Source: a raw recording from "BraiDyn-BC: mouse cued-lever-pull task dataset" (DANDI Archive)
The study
Water-restricted, head-fixed mice (25 in all) learned over 15 sessions to pull a lever with the right forelimb within 1 s of a tone and hold it for a water drop, while the dorsal cortex was imaged. The collection was made to relate cortex-wide activity to movement and learning.

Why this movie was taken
One of many sessions, not chosen for its content; it may be uneventful. Awake male, VGluT1-Cre::Ai162, 120 days old, training day 8. GCaMP6s in excitatory neurons reports population calcium, not single cells, through intact skull. Olfactory bulbs top, visual cortex bottom, left hemisphere left. Left panel: blue-excited fluorescence, fixed contrast. Right panel: blue minus violet dF/F against each pixel's 25th percentile in this clip, -4.6% (black) to +34.0% (white); some blood-flow signal remains on vessels. 0-59.4 s, 199 frames, 9 raw frames averaged in each (about 0.3 s). Scale not recorded. Tones (0.2 s): 3.8, 11.1 (missed), 16.2, 29.8 (pull too short), 36.1, 50.2, 57.7 s. Water: 4.8, 16.9, 36.7, 50.9, 58.5 s. Lever also pulled outside trials, e.g. 23.9, 24.7, 40.4, 44.6, 45.4 s. Licking: 4.0-5.8, 16.9-18.8, 24.5, 30.0-30.9, 36.9-37.8, 51.1-52.4, 58.0-59.2 s.

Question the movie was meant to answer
Does cortical activity change around tones, pulls, licking and water, where and when, and does it differ between rewarded, failed and missed trials?

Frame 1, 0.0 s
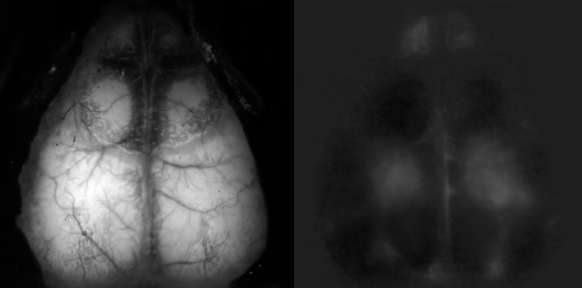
The dorsal cortex of this awake mouse is a sheet of interconnected areas: frontal motor fields behind the olfactory bulbs, limb, trunk and whisker somatosensory fields behind and lateral to them, retrosplenial cortex along the midline and visual cortex at the back. VGluT1-driven GCaMP6s sits in excitatory neurons. When many fire together, calcium enters and fluorescence rises within a few hundred milliseconds, then decays more slowly, so each patch sums thousands of cell bodies, dendrites and axons. The task asks how a tone becomes a right-forelimb pull, which should draw on left motor cortex in particular, and how water and licking then engage the network.

No tone, pull or lick has been logged yet, and the cortex is quiet but not silent. Both hemispheres show modest activity a little behind bregma, probably in hindlimb and trunk somatosensory cortex, with the right patch spreading toward parietal cortex. Frontal motor areas sit at or slightly below their low reference level. This rough symmetry fits spontaneous activity coupled through the callosum, or an unlogged posture or hindlimb movement; the frame cannot separate them. The olfactory bulbs are weakly raised, perhaps with sniffing. The midline streak follows the sagittal sinus, so it probably reflects residual blood signal rather than neurons.

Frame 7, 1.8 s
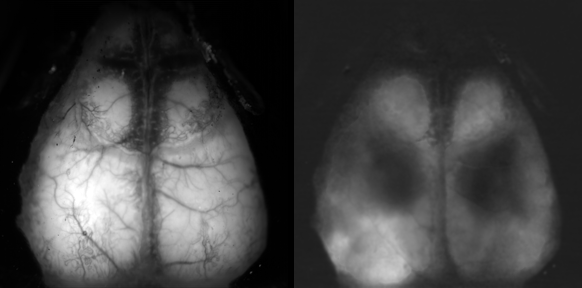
The cortex switches from weak limb and trunk activity to a large, spontaneous bilateral event, two seconds before the first tone and with no logged pull or lick. The earlier somatosensory patches fade over about a second, while a small focus grows in right posterolateral visual cortex and both medial frontal fields creep up to about 3% dF/F. Between 1.2 and 1.5 s, visual cortex and adjoining lateral areas rise abruptly in both hemispheres, with weaker recruitment of retrosplenial and medial frontal cortex. By 1.8 s both frontal motor fields have risen further and right visual cortex has already declined, while the left stays strong.

Visual cortex leads in the abrupt rise and frontal cortex peaks a frame later, which suggests activity spreading through long-range corticocortical links. The weak early frontal signal means frontal cortex was not silent before it, so shared thalamic or neuromodulatory drive could instead recruit these areas at slightly different delays. A rise within one 0.3 s frame is too fast for blood flow alone. Limb and trunk cortex stays comparatively low, and the load sensor averages well below the session mean, which argues against a strong limb movement. An arousal shift, eye movement or unrecorded visual input remains possible. Motor cortex can therefore activate without a logged pull, a caution for reading the trials.

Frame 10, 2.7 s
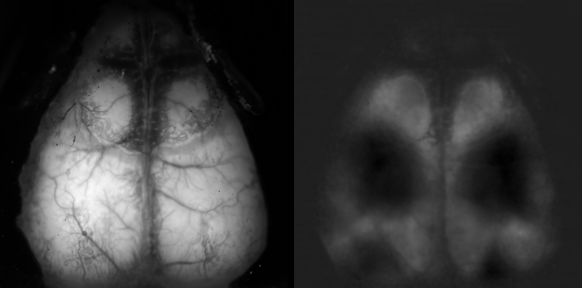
The visual part of the spontaneous event ends while frontal motor cortex stays active, so the areas recruited together now separate. Left visual cortex drops most steeply between 1.8 and 2.1 s and keeps fading. This leaves a low patch in each hemisphere, probably primary visual cortex, bordered by weakly active bands that fit higher visual and parietal areas. Such a rapid fall suggests that firing stopped almost together, with calcium clearance and GCaMP6s unbinding setting the remaining decay.

Both frontal fields hold a moderate, fairly symmetrical signal. That outlasts the visual burst, so sustained local or thalamocortical drive is more likely than leftover indicator alone. Limb and whisker somatosensory cortex meanwhile sinks below its low reference level on both sides, the low zone spreading laterally. Excitatory firing has probably fallen there, through inhibition or withdrawn drive, though imperfect blood-volume correction could deepen the dip. With the tone about a second away and no logged pull or lick, this frontal-high, somatosensory-low state could be quiet alertness, but cannot be called tone anticipation.

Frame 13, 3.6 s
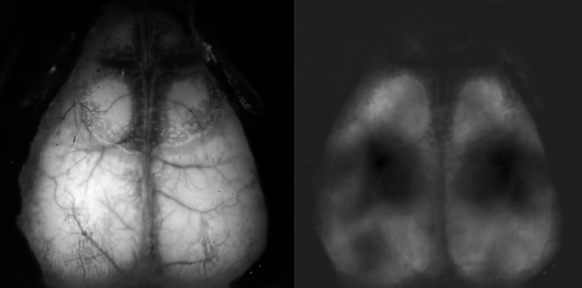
A second spontaneous bilateral burst crosses the cortex and subsides before the tone at 3.8 s. By 3.0 s, both visual cortices, both frontal motor fields and the lateral cortical margins have risen within one frame, most strongly in right posterolateral visual cortex. The near-simultaneous rise neither confirms nor excludes the posterior-to-frontal spread suggested earlier; shared thalamic or neuromodulatory drive fits as well. The recurrence also makes the 2.7 s pattern look more like a trough between bursts than a settled state of quiet alertness.

Visual activity falls through 3.3 and 3.6 s, again exposing a low patch in left visual cortex, probably V1. Limb and trunk cortex stays low throughout: its margins are only briefly recruited before the low zone widens again, so these areas take little part in the burst. Left anterolateral frontal cortex decays least. It could be preparing a movement, but no pull or lick is logged yet, and the tone cannot have caused it.

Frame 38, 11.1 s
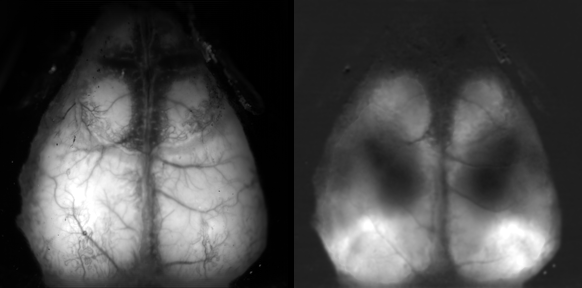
The rewarded trial turns the cortical pattern inside out, and the spontaneous pattern then returns before the missed tone. Limb and trunk cortex is still below reference at 3.9 s, starts up at 4.2 s and reaches about 15% dF/F by 4.8 s. The rise follows the tone (3.8 s) and first lick (4.0 s) but precedes the logged pull (4.6 s) and the water (4.8 s), so reward did not start it; early effort on the lever, licking and bracing remain possible. Anterolateral frontal cortex, probably including mouth fields, stays active through licking, medial frontal and probable whisker cortex sit low, and left visual cortex rises to about 12% while the right fades. The limb patches peak near 17% at 5.7 s. Their symmetry suggests whole-body bracing or postural feedback rather than a right-forelimb command alone, and the load sensor is at one of its highest levels. The bright midline streak starts with the limb signal and probably reflects blood or tissue movement in the sinus.

After licking stops, the limb signal fades by 8.7 s and the olfactory bulbs peak near 7.5 s, perhaps with sniffing. Visual cortex fires a first, mainly right-sided burst at 9.9 s and a second, bilateral one from 10.8 s that passes 30%, with frontal cortex and with limb cortex low. This build-up starts before the missed tone, so the tone did not launch it. A related state preceded the rewarded trial, so it does not by itself explain the miss.

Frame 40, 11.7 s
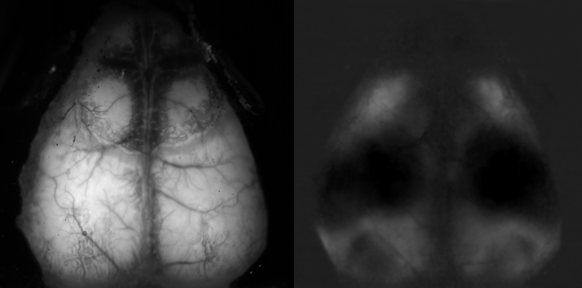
The cortex ends its visual-frontal burst in the 0.6 s after the missed tone, with no movement-like response replacing it. Visual, retrosplenial and medial frontal activity falls steeply by 11.4 s and keeps falling, again exposing a lower patch in each visual cortex, probably V1. The tone could have cut the burst short, but earlier bursts ended much like this without one. Limb cortex sinks further and its low zone spreads into lateral, probably whisker, cortex, consistent with widespread loss of excitatory drive or active inhibition; so fast and broad a fall may include some residual blood or motion signal.

Anterolateral frontal cortex is the exception: both sides stay active between 11.4 and 11.7 s while their neighbours fade. In other mouse work this region prepares licking and other actions, so the tone may have reached a preparatory network without releasing a pull, but similar persistence before the first tone makes ongoing activity equally plausible. The bilateral limb activation seen at 4.8 s is absent here, which supports linking it to movement or reward rather than to the tone alone.

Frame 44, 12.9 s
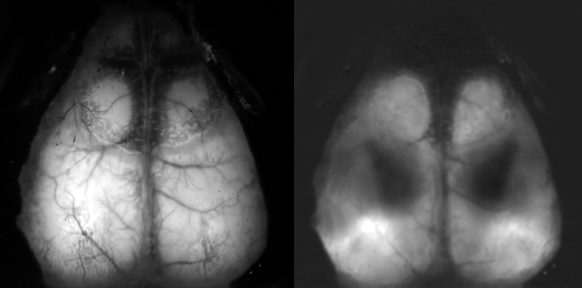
The cortex launches another spontaneous bilateral burst, about a second after the missed tone and with no logged pull or lick. Activity first sinks to its widest low at 12.0 s. Visual cortex then leads: its anterolateral parts rise on both sides by 12.3 s, while frontal cortex is still low medially. Frontal motor fields jump at 12.6 s, and by 12.9 s retrosplenial and lateral somatosensory cortex have joined, with the peak at the anterior border of left visual cortex, probably higher visual areas.

This onset lag supports the posterior-to-frontal order seen at 1.8 s, through corticocortical links or staggered thalamic or arousal drive. The order does not hold at the peak, because anterolateral frontal cortex is already highest at 12.6 s, a frame before visual cortex. Limb cortex climbs back only to slightly above its reference level, so it takes part weakly, unlike in the rewarded trial, and the load sensor stays near its lowest. The anterolateral frontal signal had faded by only about a third at 12.3 s, so it merges into the new rise. It could be lingering preparation that never released a pull, or simply slow GCaMP6s decay after the earlier burst. The delay and the earlier similar bursts make a direct tone response unlikely, though a late arousal effect remains possible.

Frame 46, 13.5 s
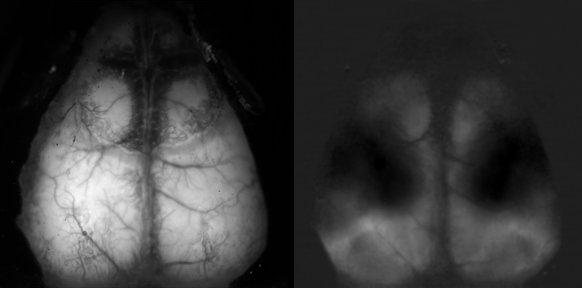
The cortex ends the spontaneous burst in two steps. From 12.9 to 13.2 s, lateral somatosensory and anterolateral frontal cortex weaken while visual cortex loses less. By 13.5 s activity has collapsed across both hemispheres. Raw fluorescence dims too, so the fall is not just a product of the blood correction, though for GCaMP6s it is steep enough that blood or motion may add to it. Excitatory cells probably stopped firing nearly together, through local inhibition or loss of shared thalamic drive.

Limb cortex drops well below reference and the low zone takes in probable whisker cortex, as after the previous burst. Visual cortex again keeps a weak active border around a lower, probably V1, patch. In frontal cortex, however, a medial strip, probably secondary motor cortex, now outlasts the anterolateral field, the reverse of 11.7 s. Bursts therefore end differently in frontal cortex, so the anterolateral persistence after the missed tone could be ordinary variation, though one comparison cannot exclude a tone effect.

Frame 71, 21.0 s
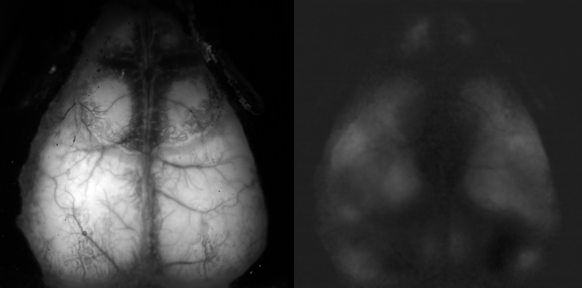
The cortex fires one more strong visual-frontal burst, then moves into the limb-dominated pattern of a second rewarded trial. At 13.8-14.1 s both visual cortices climb again to nearly 30% dF/F, about as strongly as around the missed tone, with frontal cortex near 10% and limb cortex low; the burst is gone by 15.0 s. Hindlimb and trunk patches then rise with the olfactory bulbs, reaching about 5% by 15.9 s, before the tone. Neither tone nor reward can have started this limb activity. The load sensor also increases over 14-16 s, so an unlogged posture change with sniffing is more likely.

After the tone at 16.2 s, anterolateral frontal and lateral somatosensory cortex, probably mouth and forelimb fields, begin to rise at 16.5 s, before the water, and are strong by 16.8 s as the mouse pulls and starts to lick. The probable forelimb field rises about twice as high on the left. Bursts recruit the two sides equally there, so this fits right-forelimb drive or feedback added to bilateral licking and bracing. Medial frontal and most visual cortex stays low. Limb activity outlasts licking, so licking alone cannot sustain it. The midline streak brightens with the pull and vanishes within a frame at 20.4 s, while cortex stays active, consistent with sinus blood or tissue movement. By 21.0 s left limb and lateral foci remain separate, while the right signal is broader.

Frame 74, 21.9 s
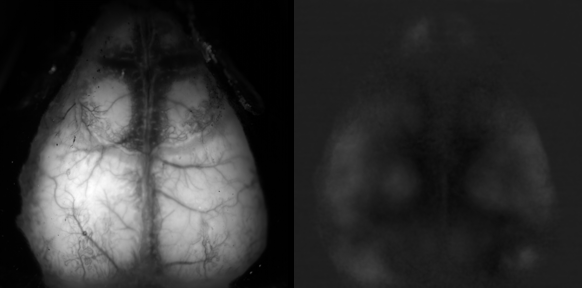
The cortex winds down the limb and lateral somatosensory activity left over from the rewarded trial, about 3 s after licking stopped and with no logged event. Anterolateral frontal cortex weakens from 21.3 s, and the left lateral focus, probably forelimb or mouth cortex, holds until 21.6 s before fading. The left hindlimb focus shrinks to a compact core, and the broader right patch dims over the same period. This graded decline contrasts with the abrupt collapse at 13.5 s. It fits a posture or movement gradually relaxing, with slow GCaMP6s decay prolonging the signal, better than synchronous silencing.

Visual cortex follows a different course: its posterolateral foci vanish by 21.3 s as the low zones deepen on both sides, then return faintly by 21.9 s while somatosensory cortex is still falling. This could be an early shift back toward the visual-frontal state, but frontal cortex has not joined. The next logged pull is 2 s away, so nothing here can be assigned to its preparation.

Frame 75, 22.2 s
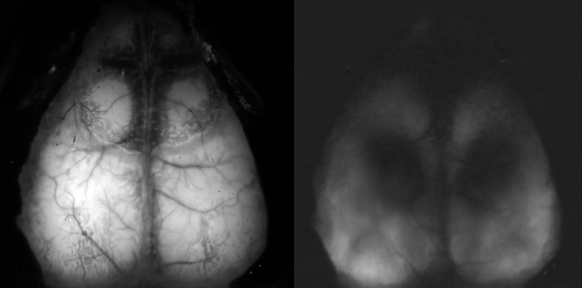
The cortex flips from the fading limb pattern back into the spontaneous visual-frontal state within one 0.3 s frame, with no logged tone, pull or lick. Visual cortex rises most, strongest in left posterior cortex, and a separate focus along its anterior border probably marks higher visual or parietal areas. Medial frontal motor fields and, more weakly, retrosplenial cortex rise on both sides. The faint posterolateral visual return at 21.9 s therefore looks like the leading edge of this burst. That fits posterior cortex starting first, although most of the visual and frontal rise is simultaneous at this sampling, so shared thalamic or arousal drive remains possible.

Limb and trunk cortex loses its left focus and becomes the low zone between active regions, while the left olfactory bulb signal fades. This switch suggests limb and visual-frontal networks alternate as a movement ends. The load sensor fits that, falling from about average over 20-22 s to a third of average over 22-24 s, though its 2 s means are too coarse to time the switch. The pull 1.7 s later is too distant to call this preparation.

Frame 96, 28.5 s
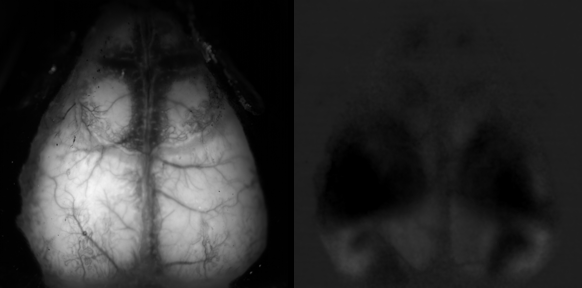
The cortex passes from a burst into a midline frontal state, then into the limb pattern around two unrewarded lever pulls. Both medial frontal fields, probably secondary motor cortex, keep climbing as visual cortex falls silent and peak near 12% dF/F at 23.1 s, with retrosplenial cortex and a left lateral focus. They are still active at 23.4 s, half a second before the first pull. This could be movement preparation, but a medial frontal strip also outlasted the burst at 13.5 s without a pull.

Limb cortex starts up at 24.0 s, just after that pull, and by 24.3 s the frontal signal has nearly faded. The rise is stronger on the left, including the probable forelimb field, as right-forelimb drive or feedback would predict. After the second pull and brief licking, the limb patches are bilateral at 25.2 s, with raised olfactory bulbs. No water came, so this pattern does not need reward; movement and posture explain it better.

The limb patches shrink to posteromedial cores by 26.4 s. Visual cortex then fires a lopsided burst at 27.0-27.3 s, near 25% on the left and about half that on the right, with only about 5% in medial frontal cortex, so visual activity need not recruit frontal cortex strongly. It collapses by 27.9 s, and at 28.2 s nearly the whole cortex is below reference. At 28.5 s somatosensory cortex remains deeply low, most on the left.

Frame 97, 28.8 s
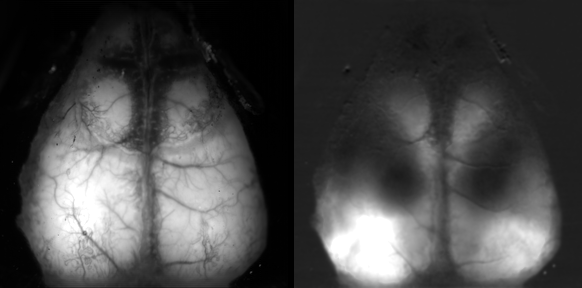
The cortex jumps from a widespread low into its visual-frontal state within one 0.3 s frame, about a second before the tone at 29.8 s. Left visual cortex responds most, passing 34% dF/F and saturating the scale, while right visual cortex rises less. Raw fluorescence also brightens over left posterior cortex, so calcium entry from synchronous firing explains this better than blood correction.

Both medial frontal motor fields reach about 12% and retrosplenial cortex joins them, clearly more than in the lopsided visual burst at 27.3 s, so frontal recruitment varies between bursts seconds apart. Hindlimb and trunk cores climb only to about reference, probably as the earlier suppression lifts rather than through strong recruitment. A deep low also preceded the burst after 12.0 s, suggesting a shared silent-to-active alternation, perhaps thalamic or arousal-driven. The visual lead could reflect posterior initiation, but both regions rise within this single step. With no logged pull or lick, this may bias the coming trial but is not a tone response.

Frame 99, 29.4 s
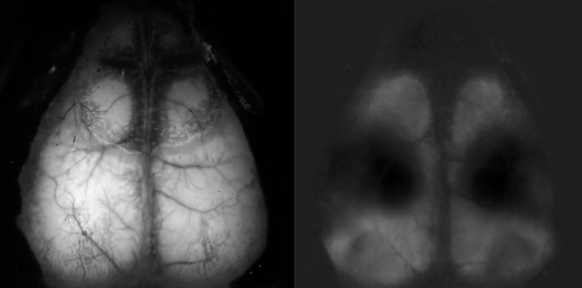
The burst moves forward and then wanes, all before the tone at 29.8 s. Visual cortex peaked at 28.8 s, but anterolateral frontal cortex peaks at 29.1 s, jumping from about 3% to 10-13% dF/F on both sides as left visual cortex falls steeply. Medial frontal cortex rose with visual cortex and only holds its level, so the delay lies in the anterolateral field. That supports posterior-to-frontal order there, through corticocortical links or spread within motor cortex, though staggered thalamic or arousal drive is as good.

Left visual cortex also dims in raw fluorescence, so excitatory firing probably dropped, though so fast a fall for GCaMP6s may include blood or motion signal. By 29.4 s both visual cortices have lost most of their signal, but the left still holds nearly twice the right, and weakly active borders surround a lower, probably V1, patch on each side.

Limb and trunk cortex sinks far below reference, and the low zone spreads laterally after brief weak lateral recruitment, suggesting inhibition or lost drive. Frontal cortex thus enters the failed trial moderately active, resembling the state before both the first rewarded tone and the missed one, so this pattern alone does not predict outcome.

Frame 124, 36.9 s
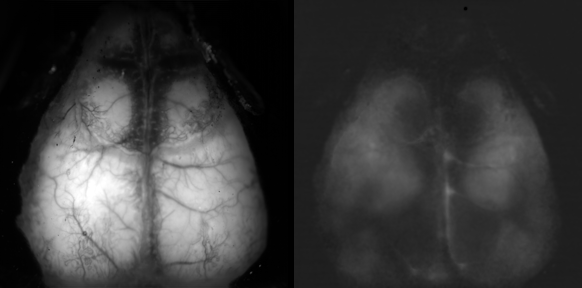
The cortex gives much the same movement pattern in a failed and a rewarded trial. Limb cortex is still at the scale floor as the tone sounds at 29.8 s and climbs past reference at 30.3 s, with the first licks (30.0 s) and the pull (from 30.1 s). At 30.6 s, during the too-short pull and unrewarded licking, anterolateral frontal and lateral somatosensory cortex, probably mouth and forelimb fields, are active on both sides, the forelimb field more on the left. The limb patches reach 9-12% dF/F at 31.5-31.8 s, after licking and lever release, and shrink to weak cores by 33.0 s. That again argues for posture or movement feedback rather than reward.

By 34.5 s lateral foci, perhaps whisker cortex, weak medial frontal cortex and left posterior visual cortex are active. The lateral and visual foci persist at 35.7 s, as limb cortex and the olfactory bulbs rise weakly before the tone.

After the tone at 36.1 s limb cortex climbs from 36.3 s and is strong by 36.6 s, around the pull and starting before the water. At 36.9 s, just after water and as licking starts, the frontal-lateral pattern is back. Limb cortex is stronger than at the same delay in the failed trial, but the failed trial's later peak is as high, so different starting states could explain it. The missed trial lacked this limb and lateral recruitment. The midline streak accompanies both attempts, consistent with sinus blood or tissue motion.

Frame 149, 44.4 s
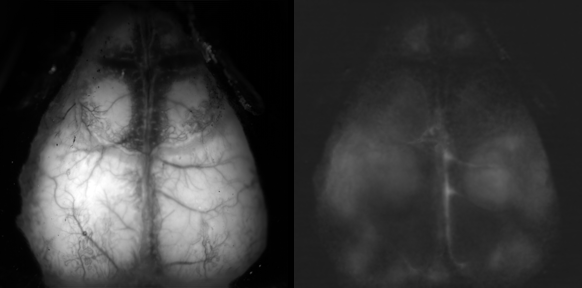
The cortex cycles from the post-reward movement pattern to a quieter-limb, visual-frontal state and back as the mouse moves toward another lever pull. Anterolateral frontal and somatosensory activity is still broad on both sides at 39.3 s, 1.5 s after licking stopped, so continuing movement or posture is likelier than licking alone. The unrewarded pull at 40.4 s brings only a small, one-frame limb rise at 40.5 s, with the sinus streak, on top of a fading pattern, so pulls vary widely in how strongly they engage limb cortex.

By 42.0 s limb cortex is low while visual, retrosplenial and medial frontal cortex activates with lateral foci. At 43.2 s compact medial frontal and lateral foci, probably whisker motor and barrel cortex, are active together. Barrel cortex projects densely to whisker motor cortex in mice (PMC5938399), so whisking could engage both. The load sensor is at its lowest, so the body was still, but no whisker record confirms whisking.

A related frontal-lateral pattern preceded the 23.9 s pull, but preparation remains unproven. Limb cortex begins to rise at 43.8-44.1 s with the sinus streak, and by 44.4 s limb and lateral cortex is active bilaterally with the olfactory bulbs while medial frontal activity has dropped. The pull is not logged until 44.6 s, so this rise cannot be pull feedback alone; body movement beginning before the pull is likelier. The streak appears here without water or licking, supporting a movement-linked origin.

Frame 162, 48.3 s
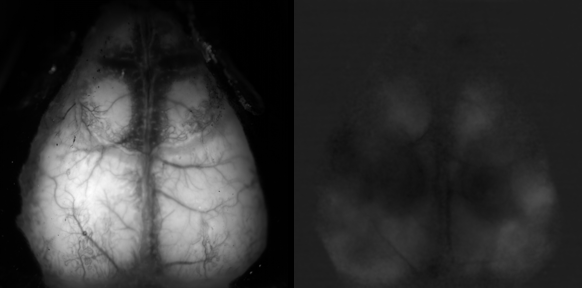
The cortex completes the movement pattern around two unrewarded pulls (44.6 and 45.4 s), then returns to its visual-frontal state. Limb and lateral somatosensory activity peaks at 45.0 s. A sharp left focus, probably forelimb cortex, reaches nearly twice the level of its right counterpart, which fits right-forelimb drive or feedback. The rest is broadly bilateral, suggesting whole-body posture too, and the load sensor is at one of its highest levels.

As the medial limb patches fade, activity lingers along the posterior edge of lateral cortex, most clearly on the left, through 47.1 s, perhaps posterior barrel or adjoining parietal cortex engaged by whisking. The olfactory bulbs peak at 46-47 s, after the cortex, probably with sniffing. The sinus streak disappears by 46.2 s while cortex stays active, again implicating blood or tissue motion.

By 47.7 s most cortex is low; by 48.3 s both frontal fields and visual cortex have risen weakly, about 2 s before the next tone.

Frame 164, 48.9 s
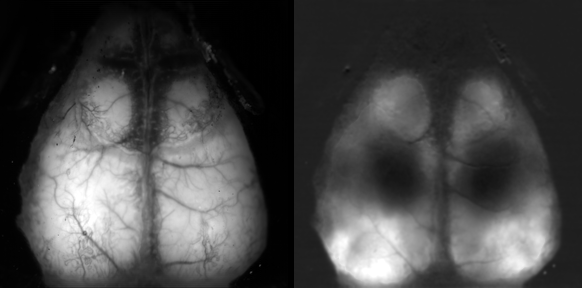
The cortex builds its faint visual-frontal activity into one of the strongest spontaneous bursts so far, with no logged tone, pull or lick and about 1.3 s before the next tone. Both visual cortices jump by 48.6 s and climb again by 48.9 s. Parts of the left reach the 34% ceiling, and raw fluorescence brightens there too, so synchronous firing and calcium entry explain the rise better than blood correction. The response is more bilateral than at 28.8 s, consistent with shared thalamic or arousal drive, or with callosal coupling.

Frontal fields were already weakly active at 48.3 s and keep rising alongside visual cortex, so this onset does not support a posterior lead. Retrosplenial cortex joins moderately. Limb and trunk cores stay near or just below reference while everything around them rises, suggesting selective inhibition or a lack of shared drive. The burst cannot be a response to the coming tone, and nothing shows that it is anticipation.

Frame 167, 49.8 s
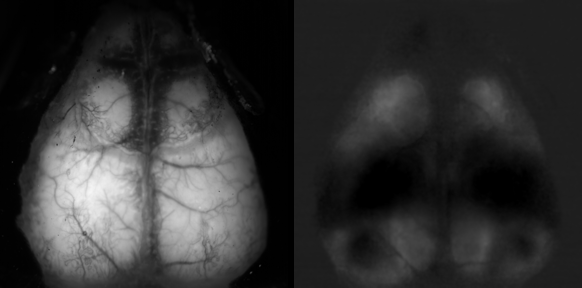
The cortex shuts down its strong burst from back to front and then sinks broadly, all before the tone at 50.2 s. Visual cortex loses about a third to a half of its signal by 49.2 s and most of it by 49.5 s, and its raw fluorescence dims too. At 49.2 s both frontal fields hold or brighten slightly, most clearly the left anterolateral one. Frontal cortex fades only from 49.5 s. The 48.9 s onset gave no posterior lead, but the later frontal peak and decay repeat the order seen at 29.1 s, through corticocortical links or staggered thalamic drive.

Within visual cortex, a probable V1 patch falls faster than its borders on both sides, so higher visual and medial areas probably stop firing later or receive separate input. Limb cortex drops from near reference to the scale floor, and the low zone spreads into probable whisker cortex, consistent with inhibition or lost drive, perhaps deepened by residual blood signal. This frontal-high, limb-low state, which also preceded the first rewarded tone and the failed one, now precedes a trial that will be rewarded, so it again does not predict outcome.

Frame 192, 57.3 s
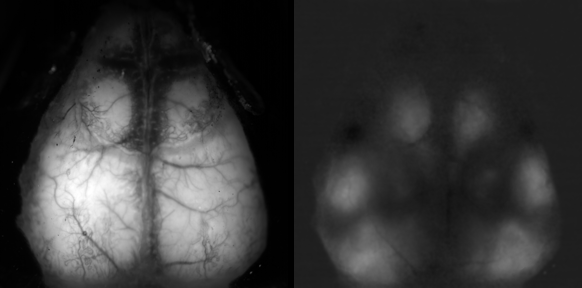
The cortex runs through the movement pattern of another rewarded trial, then settles into a different pre-tone state. After the tone at 50.2 s limb cortex leaves the scale floor at 50.4 s, around the pull (50.6 s) and before the water at 50.9 s, so reward did not start the rise. By 51.0 s, around water and lick onset, it is at 6-9% dF/F and anterolateral frontal cortex, probably mouth and forelimb fields, is active on both sides, while medial frontal and far-lateral cortex are low. Right posterior visual cortex flickers to about 10% over the same half second; the movie does not say whether movement, lever or water drives that. Limb activity outlasts licking and the pull (both over by 52.5 s), remaining broad at 53.4-53.7 s as the olfactory bulbs rise, and weakens by 54.9 s. The load sensor stays raised over 52-54 s, again fitting continuing movement or posture with sniffing. The sinus streak has gone by 54.6 s.

By 56.1 s paired medial frontal and far-lateral foci appear with posterolateral visual cortex, and all strengthen by 57.3 s while the load sensor is at its lowest. This resembles 43.2 s and is probably whisker motor and barrel cortex engaged by whisking in a still body. The far-lateral fields were low during licking, and a probable mouth field is now low, so the two networks alternate here. Limb cortex stays near reference, unlike in the bursts before earlier tones. The 57.7 s tone cannot have caused this.

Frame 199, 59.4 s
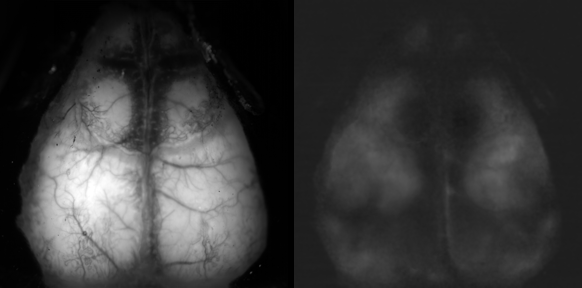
The cortex hands over from its probable whisking network to the movement network after the tone at 57.7 s. Medial frontal and far-lateral foci peak at 57.6 s, then weaken from 57.9 s. By 58.2 s frontal activity is flatter and broader, and limb cortex and the probable forelimb field have risen together on both sides. Because this precedes water at 58.5 s, reward did not start it; pulling (from 58.3 s), licking (from 58.0 s) and bracing remain inseparable.

By 58.8 s anterolateral frontal cortex, probably including mouth fields, is also strong, while medial frontal cortex falls below its surroundings. Visual cortex fades more gradually. The pattern persists at 59.4 s, just after licking stops at 59.2 s but with the lever still pulled, so licking alone does not sustain it. Its near-symmetry again suggests whole-body engagement more than right-forelimb drive.

The sinus and its side veins brighten by 57.9 s, before the limb patches are clear, probably from tissue or blood displacement at movement onset. The missed trial showed no such handover, consistent with movement rather than the tone alone driving it.

